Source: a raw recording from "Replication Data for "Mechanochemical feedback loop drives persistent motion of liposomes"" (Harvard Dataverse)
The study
A cell-free reconstitution. The E. coli ATPase MinD binds membranes with ATP; MinE stimulates its ATP hydrolysis and release. The authors combine the purified proteins with cell-sized liposomes on a negatively charged supported lipid bilayer and image by confocal microscopy (40x/1.2 water). Defaults are 2.5 µM MinD (20% mCherry-MinD), 5 µM MinE-His (20% Atto488-labelled) and 2.5 mM Mg-ATP; whether this recording used exactly these is not stated.

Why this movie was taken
It is a photobleaching (FRAP) measurement of MinD; a companion movie does the same for MinE. The bilayer is seen from above, in one panel. Magenta is mCherry-MinD; MinE and lipid are not shown. There are 80 frames, 0.377 s apart, from 0 to 30.3 s (printed clock, seconds). The bleach falls between frames 10 and 11 (frame 11 is at 4.3 s), so bleaching itself is not seen. Red circles mark measured regions: 1 and 2 bleached, 3 the unbleached reference (inferred from the images). Scale bar 2 µm; about 0.05 µm/pixel after 2x enlargement. This is the authors' rendered AVI, contrast unchanged. The bright spots are not identified in the record.

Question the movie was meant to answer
How does mCherry-MinD fluorescence in the bleached circles behave over time after the bleach, compared with the reference circle?

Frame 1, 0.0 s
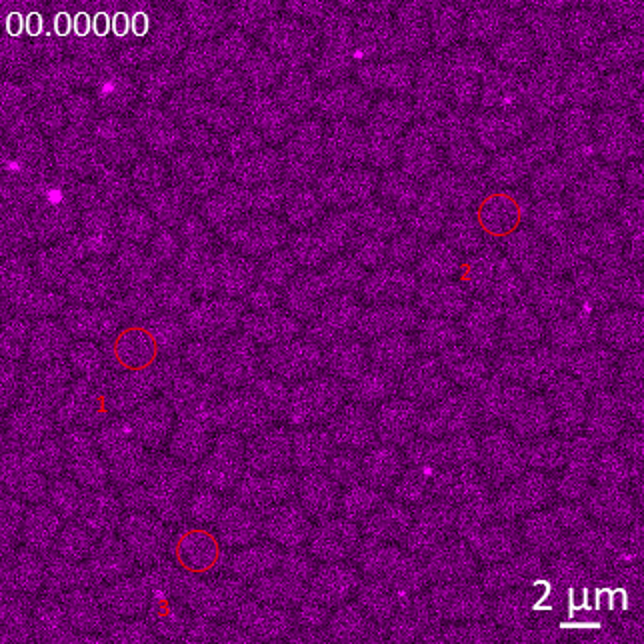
MinD and MinE are the two halves of an ATP-driven binding cycle on this bilayer. From other work, ATP-bound MinD dimerises and inserts its amphipathic helices into anionic lipid, recruiting more MinD and MinE; MinE then triggers hydrolysis, and MinD drops into solution, swaps ADP for ATP and can rebind. In E. coli this cycle drives pole-to-pole oscillation; on flat bilayers it can produce waves or near-stationary patterns.

Bleaching will mark the MinD in circles 1 and 2, each about 2 µm wide. Any returning fluorescence would have to come from unbleached MinD arriving from solution or sliding in along the membrane; persistent darkness would mean MinD is held in place. Circle 3 reports changes not caused by the bleach.

Before the bleach, mCherry-MinD covers the whole field at a similar level, as expected for a membrane with abundant bound MinD, though part of the signal may be from solution. Faint, dimmer seams divide it into patches a micrometre or two across, possibly a fine MinDE pattern, with no broad wave front in view. All three circles match their surroundings. The few bright spots are probably MinD aggregates or MinD on small lipid structures. A single frame cannot show turnover, so an apparently uniform layer may still be exchanging rapidly.

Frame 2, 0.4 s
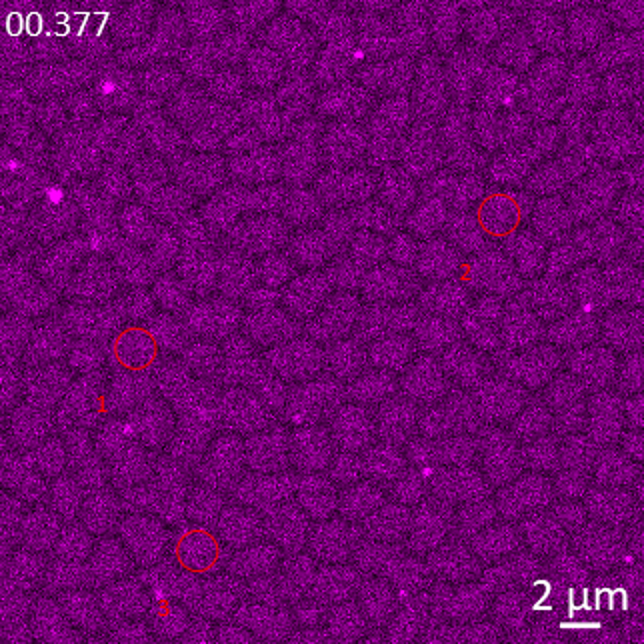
MinD on the bilayer appears to be at or near a steady state: over this 0.4 s, mCherry-MinD stays at about the same level across the field, with no wave front or spreading depletion. If MinD is cycling, attachment and release are therefore roughly balanced at this scale, but a constant total would look the same if the proteins were not exchanging at all. Circles 1 and 2 still match circle 3, giving a shared starting level for the bleach.

The dim seams lie in the same places as in the first frame once fine grain is smoothed away, so MinD is arranged in real patches about 2 µm apart with MinD-poor lines between them, and their ragged outlines are detector noise. A standing MinDE pattern is the likely cause, since near-stationary meshes are known for these proteins on flat bilayers (PMC8175580), although a flaw pattern in the lipid would also stay put. Most of the brighter spots keep their positions too, so they are probably MinD-rich aggregates or lipid particles stuck to the bilayer rather than drifting in solution.

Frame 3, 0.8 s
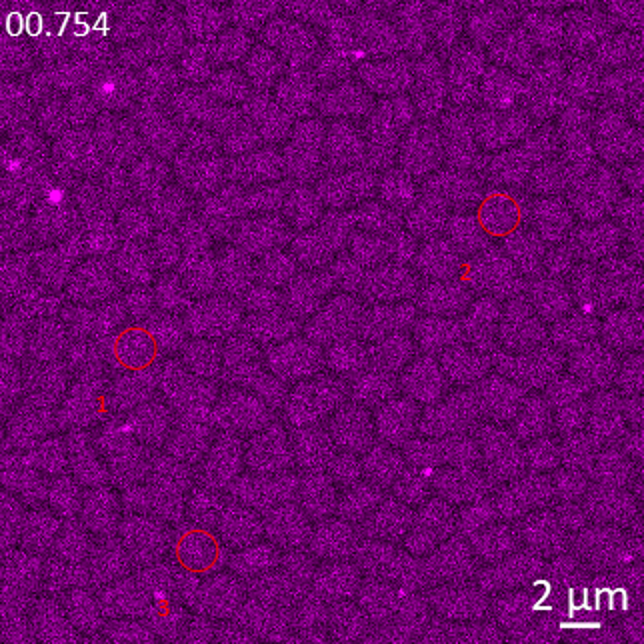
MinD coverage of the bilayer did not visibly change over this interval. mCherry-MinD holds the same level across the field and circles 1 and 2 still match circle 3, so no wave is passing through and imaging alone is not visibly bleaching the protein. This steadiness extends the pre-bleach baseline, but it still cannot separate balanced binding and release from a layer that is not exchanging.

The MinD-poor seams stay where they were, including around circle 2, so the patch pattern is not rearranging within 0.4 s. A fixed outline does not mean fixed molecules: a standing reaction pattern could keep its shape while MinD enters and leaves every patch. The bright spots also stay in place, which fits MinD-rich particles stuck to the membrane, and the varying brightness of the weaker ones is no more than measurement flicker.

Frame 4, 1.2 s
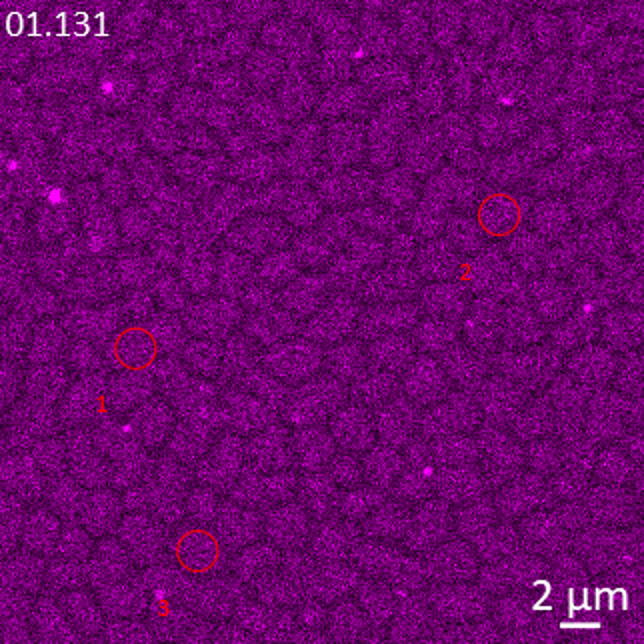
MinD on the bilayer remains at its pre-bleach steady state. mCherry-MinD shows no wave, depletion or overall loss by 1.13 s, and circles 1 and 2 still match circle 3. Any binding and MinE-driven release must therefore be balanced over areas the size of a circle, though turnover itself stays hidden until the bleach marks a subset of the molecules.

The MinD patches and their dim seams again keep their places, including in the membrane around circle 1, and the fourth frame resembles the first almost as closely as neighbouring frames resemble each other. The pattern is therefore standing on this timescale, with MinD about a fifth lower along the seams than inside the patches. The weak spots beside circles 1 and 2 have not moved either, so the weaker particles are probably also attached to the membrane.

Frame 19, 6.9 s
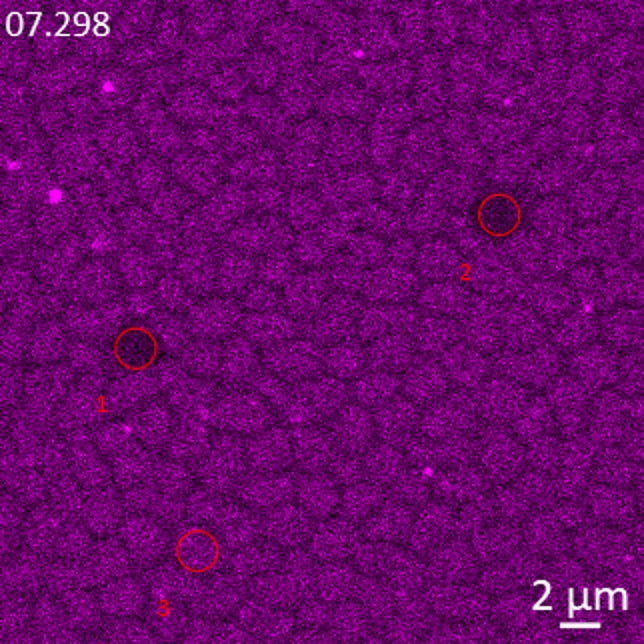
Unbleached MinD is already replacing bleached molecules. The bleach cut mCherry-MinD in circles 1 and 2 to about 42–45% of its starting level; by 7.3 s, 3–4 s after the bleach, both have risen to about 60%, close to a third of the loss, though they are still clearly darker than their surroundings. Circle 3 matches the rest of the field, which has faded by only about 2%, so the loss is local.

Free MinD would cross a 2 µm circle in well under a second, so the dark spots show that most of the pre-bleach signal came from membrane-held MinD, settling the doubt in my first note. The signal left just after the bleach could be solution MinD, incomplete bleaching or detector offset.

Both dark areas remain compact and refill evenly from centre to edge; their narrow dim rim was there from the first frame after the bleach. That favours binding from solution over inward sliding, although MinD mixing quickly inside one patch and leaking slowly across its seams could look similar. The seams keep their places, so the bleach has not disturbed the pattern. MinD is therefore exchanging on a scale of seconds, though a fixed fraction is still possible.

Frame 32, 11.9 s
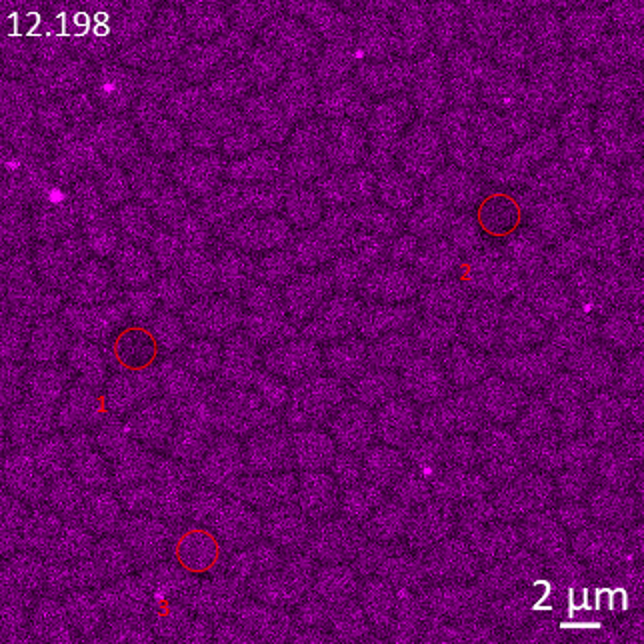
MinD in the bleached patches is being replaced: between 7.3 and 12.2 s, mCherry-MinD has risen in circles 1 and 2 from about 60% to 75% of its starting level relative to the field, so just over half of the loss is regained, although both remain darker than the surrounding membrane. Circle 3 stays level with the field, so labelled MinD is renewing locally while total coverage holds. This argues against a wholly fixed layer and favours the balanced turnover I could only propose before the bleach, although some bleached mCherry may also have recovered on its own.

The dark areas fade evenly, with the centre as bright as the inner edge, and do not close in or widen. That fits bleached MinD leaving, probably after MinE-triggered hydrolysis, and unbleached MinD binding from solution. Lateral movement could still contribute, particularly if MinD mixes freely inside a patch. Recovery over seconds suggests membrane residence of similar length; whether some MinD is immobile remains open. The surrounding patches keep their outlines while this exchange goes on.

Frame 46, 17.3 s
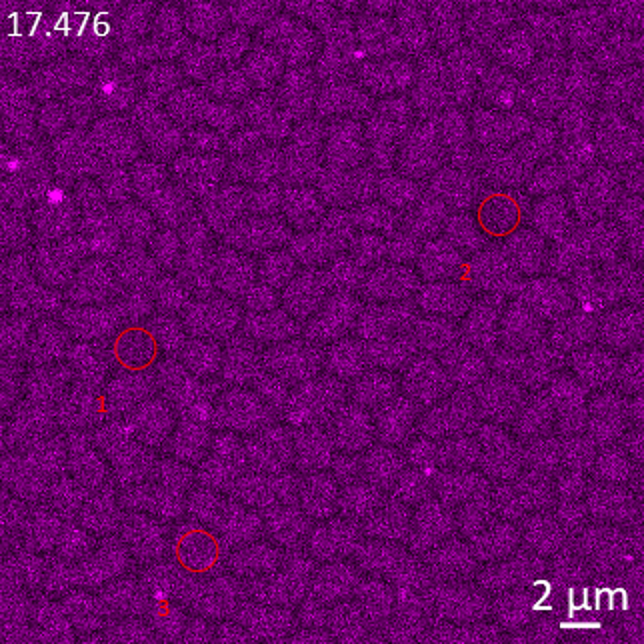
Unbleached MinD has now replaced most of the bleached protein: by 17.5 s, about 13 s after the bleach, circles 1 and 2 have regained roughly 70% of what they lost. They are still about 16% below their starting level relative to the field, well beyond the few per cent by which one MinD patch differs from another. Circle 3 remains level with the field, which has dimmed by only about 5% since the start, so MinD is being renewed while its total coverage stays roughly constant.

This makes a large permanently held fraction unlikely, though a smaller one, or slow exchange still under way, could explain the remaining dimness. If replacement is mainly by binding from solution, a typical MinD stays on the membrane for several seconds up to perhaps ten, probably until MinE triggers ATP hydrolysis and release. The dark patches have faded without a spreading halo, which still favours exchange with solution. The bright particles remain attached in place, though this says nothing about whether the MinD on them is exchanging, since they were not bleached.

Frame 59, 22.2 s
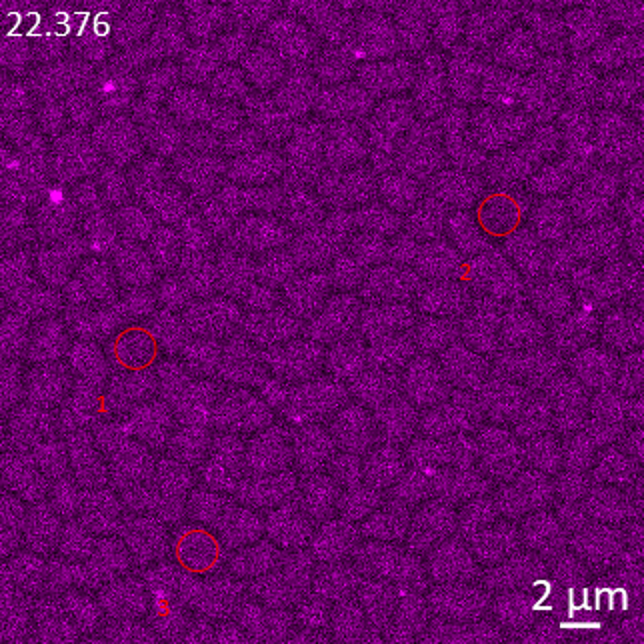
Exchange of MinD in the bleached patches is slowing but not finished. By 22.4 s, about 18 s after the bleach, mCherry-MinD in circles 1 and 2 has regained about three quarters of its loss and sits some 13% below its starting level relative to the field, a deficit that single noisy frames largely hide. The gain since 17.5 s is only a few per cent and is clearer in circle 1 than in circle 2, whereas the rise before that was obvious. Such slowing is expected as fewer bleached molecules remain to be replaced, though a long-lived MinD fraction would look similar.

Circle 3 stays level with the field, which has lost only about 5% since the start, so the layer nearly keeps its coverage, and its patch pattern, while its molecules turn over. Bleached MinD that leaves is probably diluted in the much larger pool in solution. Some could rebind nearby first, so my earlier residence estimate of several seconds is better read as an apparent exchange time; individual binding events may be shorter. The bright particles remain in place.

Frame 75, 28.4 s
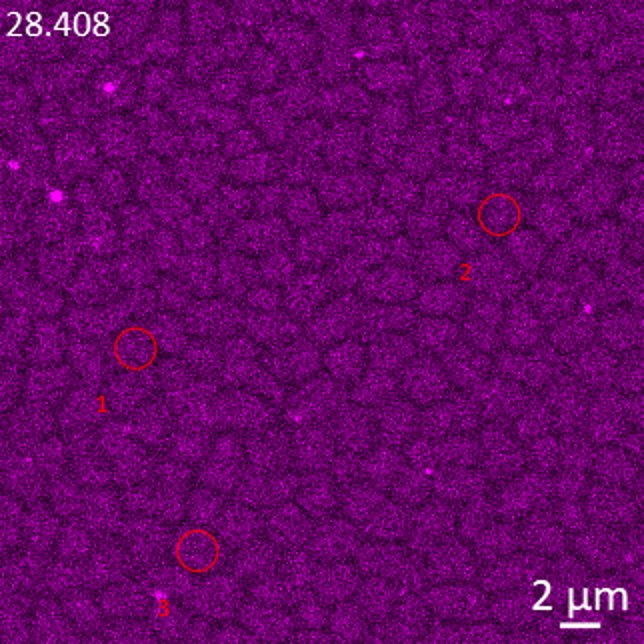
MinD in the bleached membrane is still exchanging slowly. By 28.4 s, about 24 s after the bleach, mCherry-MinD in circles 1 and 2 is hard to tell by eye from the surrounding patches, but it has risen by about another 5% of its starting level since 22.4 s and remains 7–8% below that level relative to the field. Some 85–90% of the loss is therefore regained. Most of the bound MinD is exchangeable, and the last part could be slow exchange still under way or a small, long-lived fraction.

The field still shows no wave or large-scale depletion, and its patches and seams keep their places, as expected if attachment and release balance while individual molecules turn over. Circle 3 stays level with the field. MinE-triggered hydrolysis is the likely release step, but MinE and ATP use are not seen here, and lateral exchange cannot be ruled out. The bright particles also stay in place.

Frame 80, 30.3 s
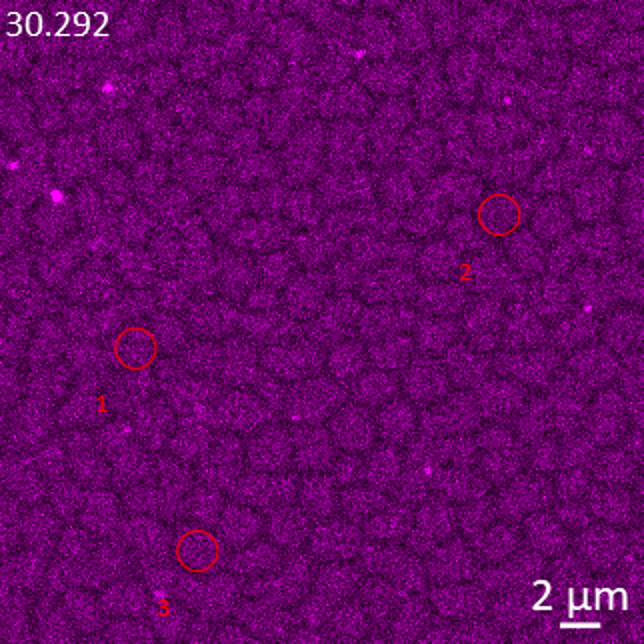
MinD exchange is nearly complete at the end of the recording: at 30.3 s, about 26 s after the bleach, mCherry-MinD in circles 1 and 2 stands at about 92–94% of its starting level relative to the field, with no change since 28.4 s that can be separated from flicker. About 70% of the loss was regained in the first 13 s, and the whole course fits a single exponential with a time constant of roughly 9–10 s. A true plateau is not established, and slow exchange or a small long-held fraction could account for the rest. Circle 3 still follows the field, which has faded by about 6% in all.

The MinD patches and the dim seams between them keep nearly the same outlines from the first seconds to the last, although most of the protein in the bleached patches was replaced meanwhile. The pattern is therefore standing in shape but dynamic in its molecules, as expected if binding and MinE-driven release balance at each place, though an underlying lipid template would also hold it fixed. Binding from solution remains the likelier route, with lateral movement not excluded.

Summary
MinD cycles between membrane and solution. From other work, ATP-bound MinD dimers bind anionic lipid and MinE triggers their hydrolysis and release. Here mCherry-MinD formed a standing mosaic of patches about 2 µm apart, separated by seams about a fifth dimmer, with no travelling wave. By 4.3 s circles 1 and 2 were sharply darker, so most of the signal belonged to membrane-held MinD, because free protein would have refilled them in under a second. Unbleached MinD made good about 30% of the loss by 7.3 s, just over half by 12.2 s, 70% by 17.5 s and close to 90% at the end. The dark areas refilled evenly from centre to edge and did not widen, which favours exchange with solution over slow inward spreading, though fast mixing inside a patch with slow leakage across its seams is not excluded. Circle 3 followed the field, which faded by only 6%, and the patches kept their outlines throughout, so coverage and pattern were maintained while molecules turned over. MinE and ATP hydrolysis, the likely drivers of release, were not observed.

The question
MCherry-MinD fell abruptly to about 42–45% of its starting level in the bleached circles, then recovered roughly exponentially with a time constant of 9–10 s (half of the loss regained 6–7 s after the bleach), to 94% in circle 1 and 92% in circle 2 relative to the field. Reference circle 3 showed no comparable drop or rise, staying within a few per cent of the field. The movie answers this clearly. The evidence is the frames at 0.0–3.4 s (baseline), 4.3 s (darkest), 7.3 s and 12.2 s (rising), 17.5–22.4 s (slowing) and 30.3 s (nearly recovered). The circles were still rising slowly after 22 s, so the final level is uncertain; slow exchange, a small immobile fraction or bleached protein returning could each explain the gap. These values come from a rendered movie and assume its display is linear, and some spontaneous recovery of mCherry cannot be excluded.

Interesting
1. MinD keeps a fixed fine pattern while most of its molecules are replaced. The seams hold their places over 30 s, and in the companion recording MinE forms a bright mesh of similar spacing, so the MinD-poor seams are probably MinE-rich. Quasi-stationary meshes are known for Min proteins in vitro (PMC8175580). Confidence is high for the standing pattern and moderate for its cause; imaging MinD, MinE and lipid together and omitting ATP would test it.

2. MinD may turn over much faster than MinE. In the companion recording, bleached MinE regains half of its loss only after roughly four minutes, against 6–7 s for MinD here. MinE, or its His tag, may be held on the membrane or handed between successive MinD molecules. Confidence is moderate for the difference, since identical conditions are not stated, and low for the reason; bleaching both proteins in one membrane and comparing untagged MinE would test it.

3. MinD exchange may include local rebinding, so the recovery time could exceed individual binding times. This is a guess. Bleaching different spot sizes, tracking single MinD molecules and varying MinE would separate rebinding, diffusion and residence.

